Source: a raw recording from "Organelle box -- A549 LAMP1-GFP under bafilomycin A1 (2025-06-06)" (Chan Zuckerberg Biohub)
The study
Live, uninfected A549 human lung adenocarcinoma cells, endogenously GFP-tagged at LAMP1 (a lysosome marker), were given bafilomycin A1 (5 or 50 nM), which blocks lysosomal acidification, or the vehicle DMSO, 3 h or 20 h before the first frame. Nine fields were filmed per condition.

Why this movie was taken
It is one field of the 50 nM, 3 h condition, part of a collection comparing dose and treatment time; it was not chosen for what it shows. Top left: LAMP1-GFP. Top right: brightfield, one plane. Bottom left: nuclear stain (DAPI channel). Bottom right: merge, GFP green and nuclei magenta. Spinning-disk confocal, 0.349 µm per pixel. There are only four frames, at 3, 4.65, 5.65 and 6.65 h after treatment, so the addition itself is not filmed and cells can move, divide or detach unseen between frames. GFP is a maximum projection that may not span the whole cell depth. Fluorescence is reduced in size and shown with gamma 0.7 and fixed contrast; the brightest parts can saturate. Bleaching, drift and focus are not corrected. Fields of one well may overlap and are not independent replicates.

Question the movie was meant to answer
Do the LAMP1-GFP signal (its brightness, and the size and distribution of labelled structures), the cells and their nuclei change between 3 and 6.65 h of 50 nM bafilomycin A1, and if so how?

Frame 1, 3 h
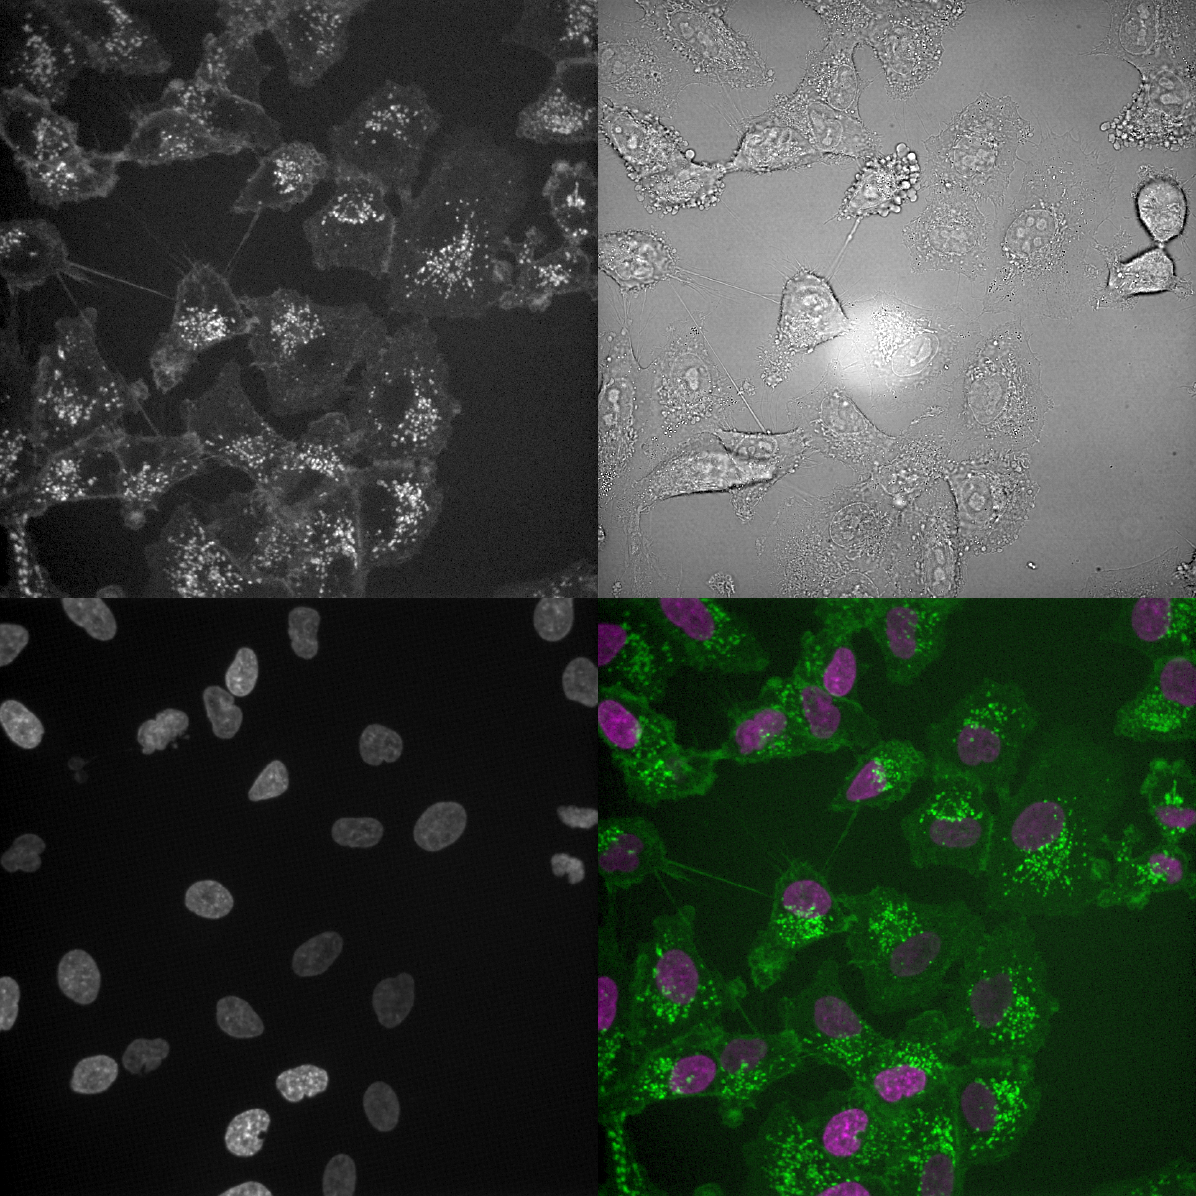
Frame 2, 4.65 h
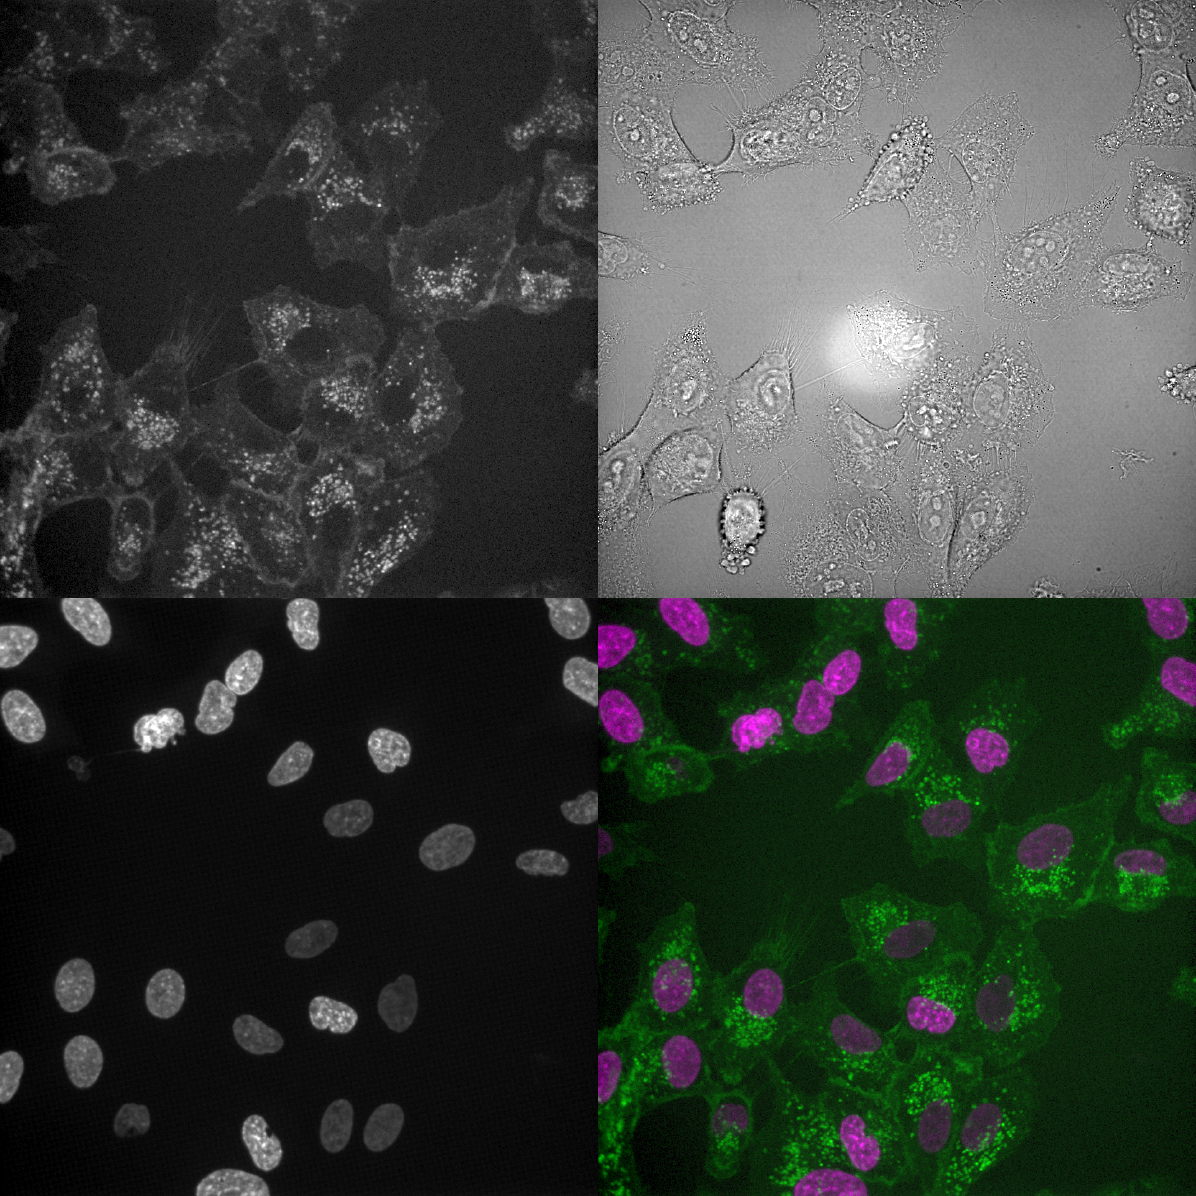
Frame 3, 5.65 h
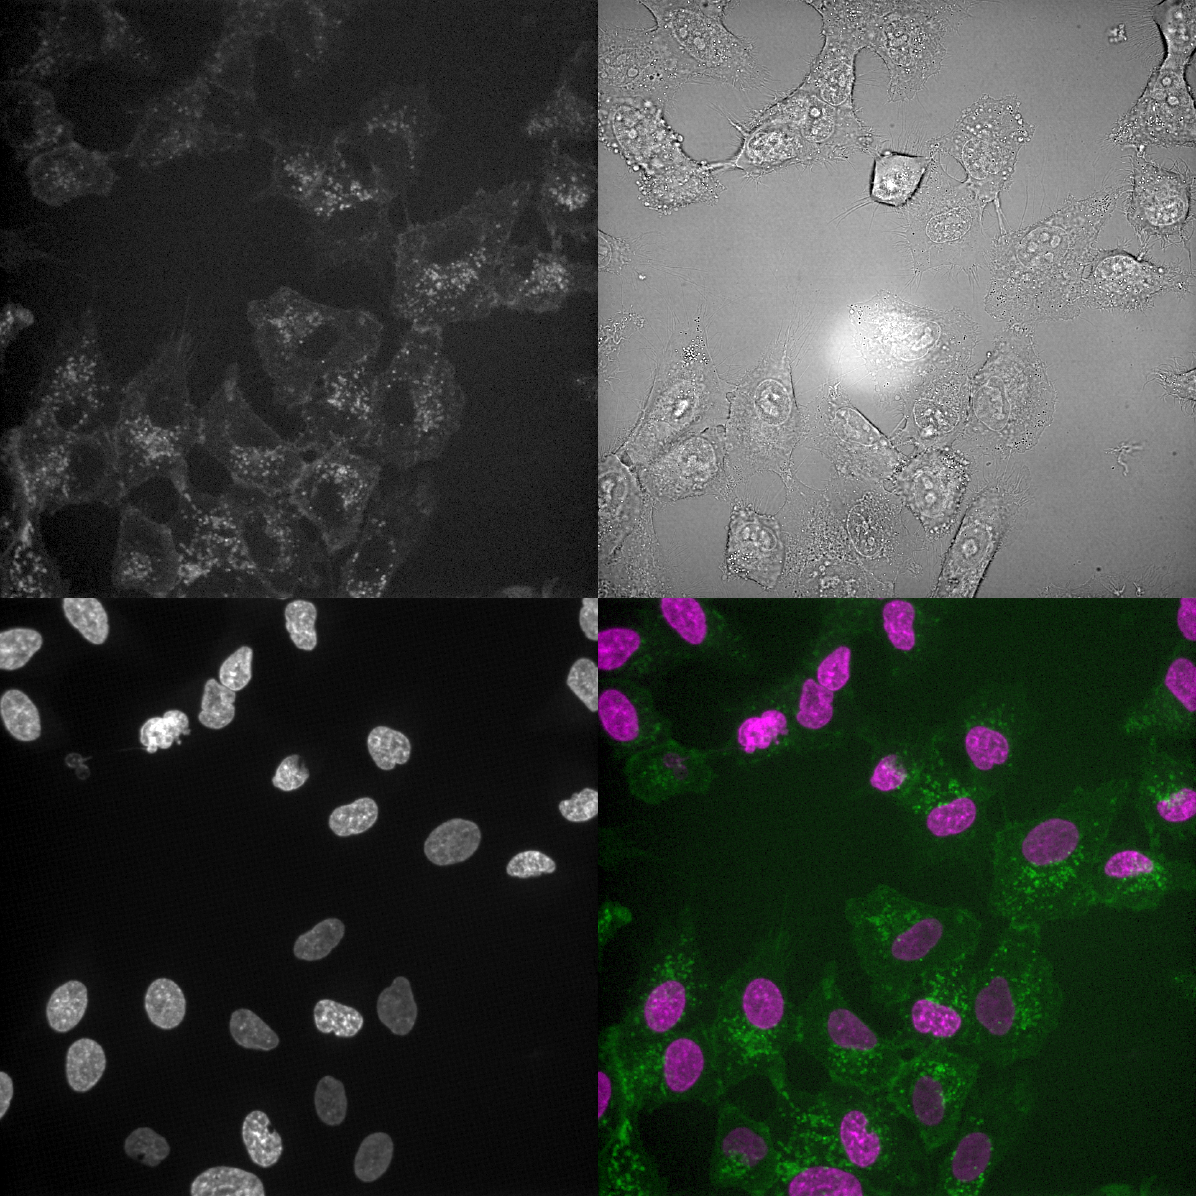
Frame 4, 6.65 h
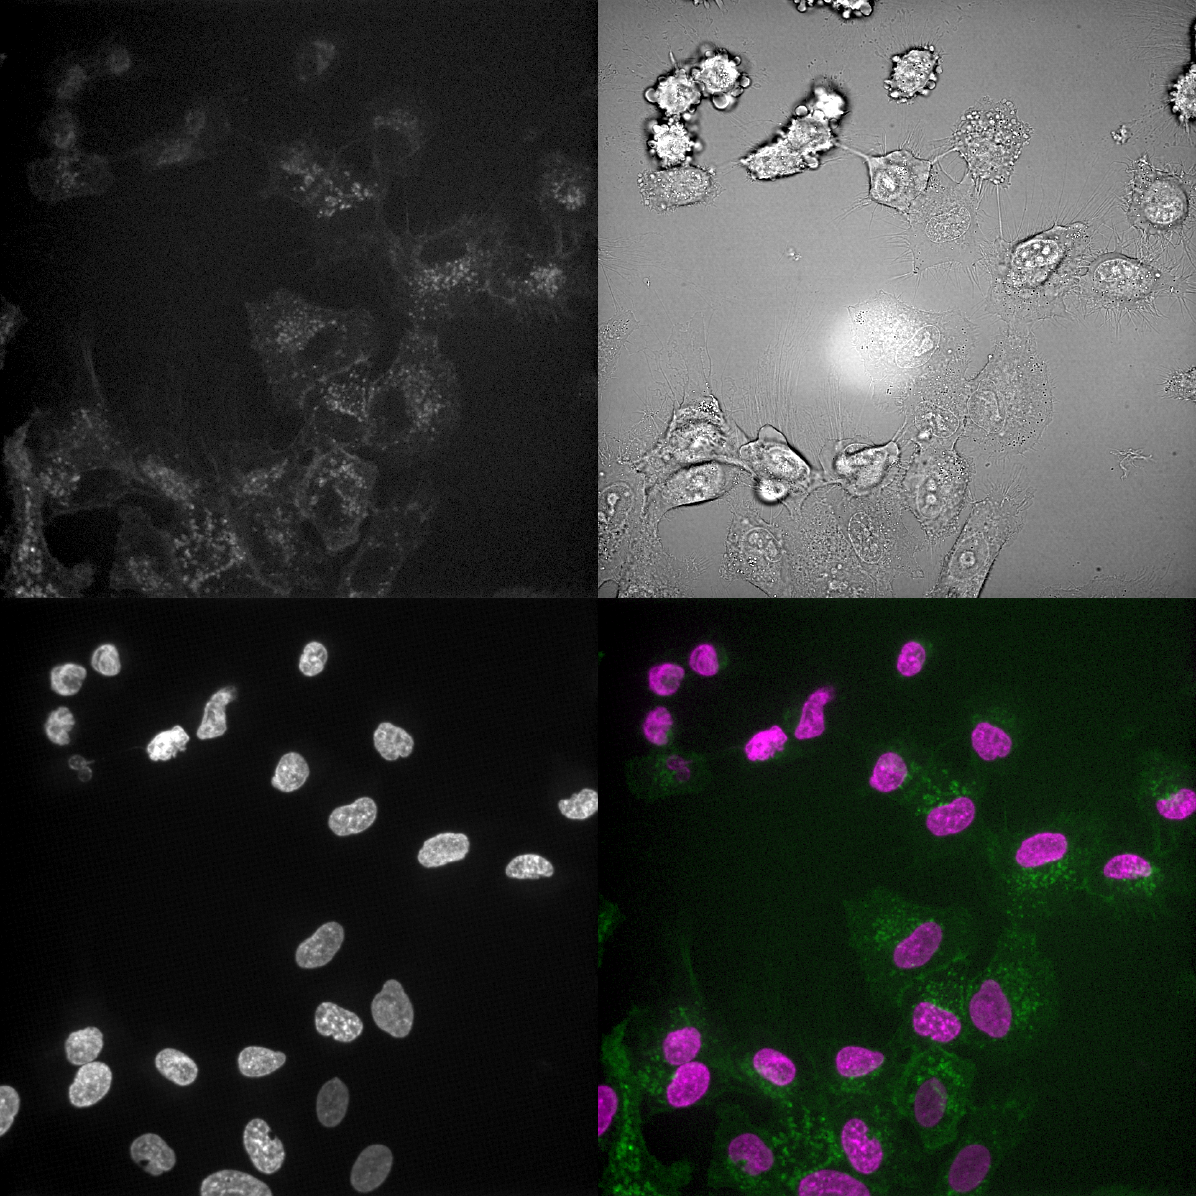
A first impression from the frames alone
Regional dye gain and LAMP1-GFP dimming precede collective rounding by about two hours. Seen: by 4.65 h the upper cells had lost the most perinuclear LAMP1-GFP and their nuclei had brightened about twofold, while they were still spread. Between 5.65 and 6.65 h many of these cells became rounded and blebbed, with small wrinkled nuclei. Earlier notes report the same order in one vehicle (DMSO) field. Inference: local light dose on dye-loaded cells could bleach GFP and cause delayed injury. A local loss of dye export or of cell health could also come first and produce all three signs. The long, fairly uniform lag suggests damage that accumulates to a threshold of adhesion loss.

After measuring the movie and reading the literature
Dimming, dye-filled patch of cells later rounds up
In two of six fields, one of them without drug, a patch of cells lost lysosome fluorescence faster and took up DNA dye earlier while still spread, then mostly rounded up one or more frames later; bafilomycin is not needed for this, and local light damage is the likeliest but untested cause.

What is untested comes first. Light dose was not varied, stage positions and exposure are not in the record, and the relevant neighbouring fields could not be opened. The cause is therefore inferred.

The upper cells do behave as described. By 4.65 h their nuclear stain had risen 2.58-fold (median of 7 tracked cells) against 1.11-fold in 14 others, and perinuclear LAMP1-GFP contrast had fallen to 0.56 against 0.74. They were still spread at 5.65 h. By 6.65 h, 6 of 7 passed the rounding threshold and 0 of 14 others did. The boundary was chosen by eye, but a search-corrected test finds a significant spatial split for dye (p=0.0005) and GFP (p=0.025). Only one of five other fields shows the same for both. The other cells reached the same dye level later.

That other field received only DMSO: 10 of 15 cells in its patch passed the rounding threshold (images). Two sister fields with 50 nM bafilomycin show no collective rounding. The drug is thus not needed, though a contribution here is not excluded. In the DMSO patch rounding came one frame after the precursor, so a uniform two-hour lag is not supported.

Over six fields, 14 of 17 cells with early dye gain and strong GFP loss rounded, against 0 of 11 with early gain and normal GFP. All 17 lie in the two affected fields and 9 of the 11 do not, so this is largely a contrast between fields. A stricter rounding threshold cuts the main field to 2 of 6.

Extra local light on dye-loaded cells is my first explanation, at about 0.5. In the main field the patch bleached with an exponent near 1.9, then 1.6, relative to the rest, and started at 0.63 of its GFP contrast. Against it: the DMSO patch did not start dimmer (1.05), no consistent straight edge was found, the same grid position in another well lacks a patch, and dye gain spreads down the field (rho 0.79). A local failure of health or dye export coming first remains at 0.3.

Maximum projection and black-point clipping can distort late GFP values, especially at the left edge and in rounded cells. They do not produce the early dye gain or the brightfield rounding.

Delayed, dose-dependent light injury is known; the nearest opened paper is PMC12738901. What remains new is only the order of signs in two patches. A dye-free, low-light control with stage coordinates would decide it.

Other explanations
1. Local failure of cell health or dye export comes first (0.3). FOR: step-like dye jumps spreading down the field (rho 0.79, p<0.0001) and spatial clustering of jump time in baf50 000001 without rounding (I=0.68); no straight edge; the DMSO patch was not dimmer at the start. AGAINST: early dye gain with normal GFP was followed by rounding in 0 of 11 cells. However, 9 of those 11 lie in unaffected fields and only 2 in affected ones, so this contrast is mostly between fields and is weak evidence.

2. Bafilomycin toxicity as sole cause (0.05). AGAINST: it occurs in a DMSO field; two sister fields in well 06 show none. An added contribution of the drug in main is not excluded.

3. Display, projection or focus (0.05 for the whole pattern). FOR: at the far left edge GFP falls below the black point (61% zero pixels at x<25 in frame 4), which exaggerates loss there; upper puncta are somewhat less sharp than the rest (fine/coarse ratio 0.97 against 1.09 at frame 2, 0.78 against 0.94 at frame 4). AGAINST: dye gain and brightfield rounding are independent of it, and background in the upper band is close to the rest in frames 1-2.

4. Chance or a local medium or density effect (0.1). Only two patches exist.

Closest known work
Nearest opened: PMC12738901 (PhotoFiTT). Same: light dose harms adherent cells, near-UV most (385 nm effects from 0.6 J/cm2), and stress rounding is recognised apart from mitotic rounding. Differs: controlled dose, CHO/HeLa, mitotic delay as main readout. In the passages read, no DNA-dye gain or GFP loss as precursor.

PMC11567556 (opened). Same: dose-dependent damage not immediately visible, blebbing as a sign, bleaching as an indicator of excess light. Differs: enteroids; drug efflux was NOT disturbed at high dose, which weighs against an efflux-loss step.

PMC11468280 (opened). Hoechst live imaging at low dose without detected phototoxicity.

PMC3599614 (opened). Hoechst without evident toxicity over 6 h in neurons.

PMC5381900 (abstract only). Hoechst is exported by ABCG2.

PMC8718804 (abstract only). Blue light and PC3 motility.

Left as new: only the described order, dye gain and GFP loss before rounding, in two patches.

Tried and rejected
- Uniform lag of about two hours: not supported; in DMSO 8 of 15 cells are over threshold one frame after the precursor.
- Twice-per-cycle exposure as a shared explanation: frame-1 dimming present in main, absent in the DMSO patch.
- Fixed camera or grid footprint: same grid index in another well lacks the patch.
- Straight bleaching edge: none consistent; main's strongest hits lie at the clipped left edge, DMSO hits differ between frames.
- Field overlap by cross-correlation: inconclusive, weak control.
- Ratio maps of smoothed GFP: dominated by cell movement.
- Per-cell link of early GFP loss with dye gain: rho -0.49 and -0.47 in the two affected fields, not significant in the other four.
- Nuclear gain against later GFP-independent rounding: dye gain correlates with brightfield contrast only in the two affected fields (0.58, 0.62).
- Threshold sensitivity: the joint class keeps most rounded cells across dye 1.5-2.2 and GFP 0.6-0.7; with GFP<0.6, 1 early-gain cell with 'normal' GFP rounds; with contrast 0.18, 2 cells in unaffected fields count as rounded; with 0.22, main falls to 2 of 6.
- In baf 5 nM 002001 the upper cells also kept slightly less GFP (0.67 against 0.74, p=0.04) and did not round.

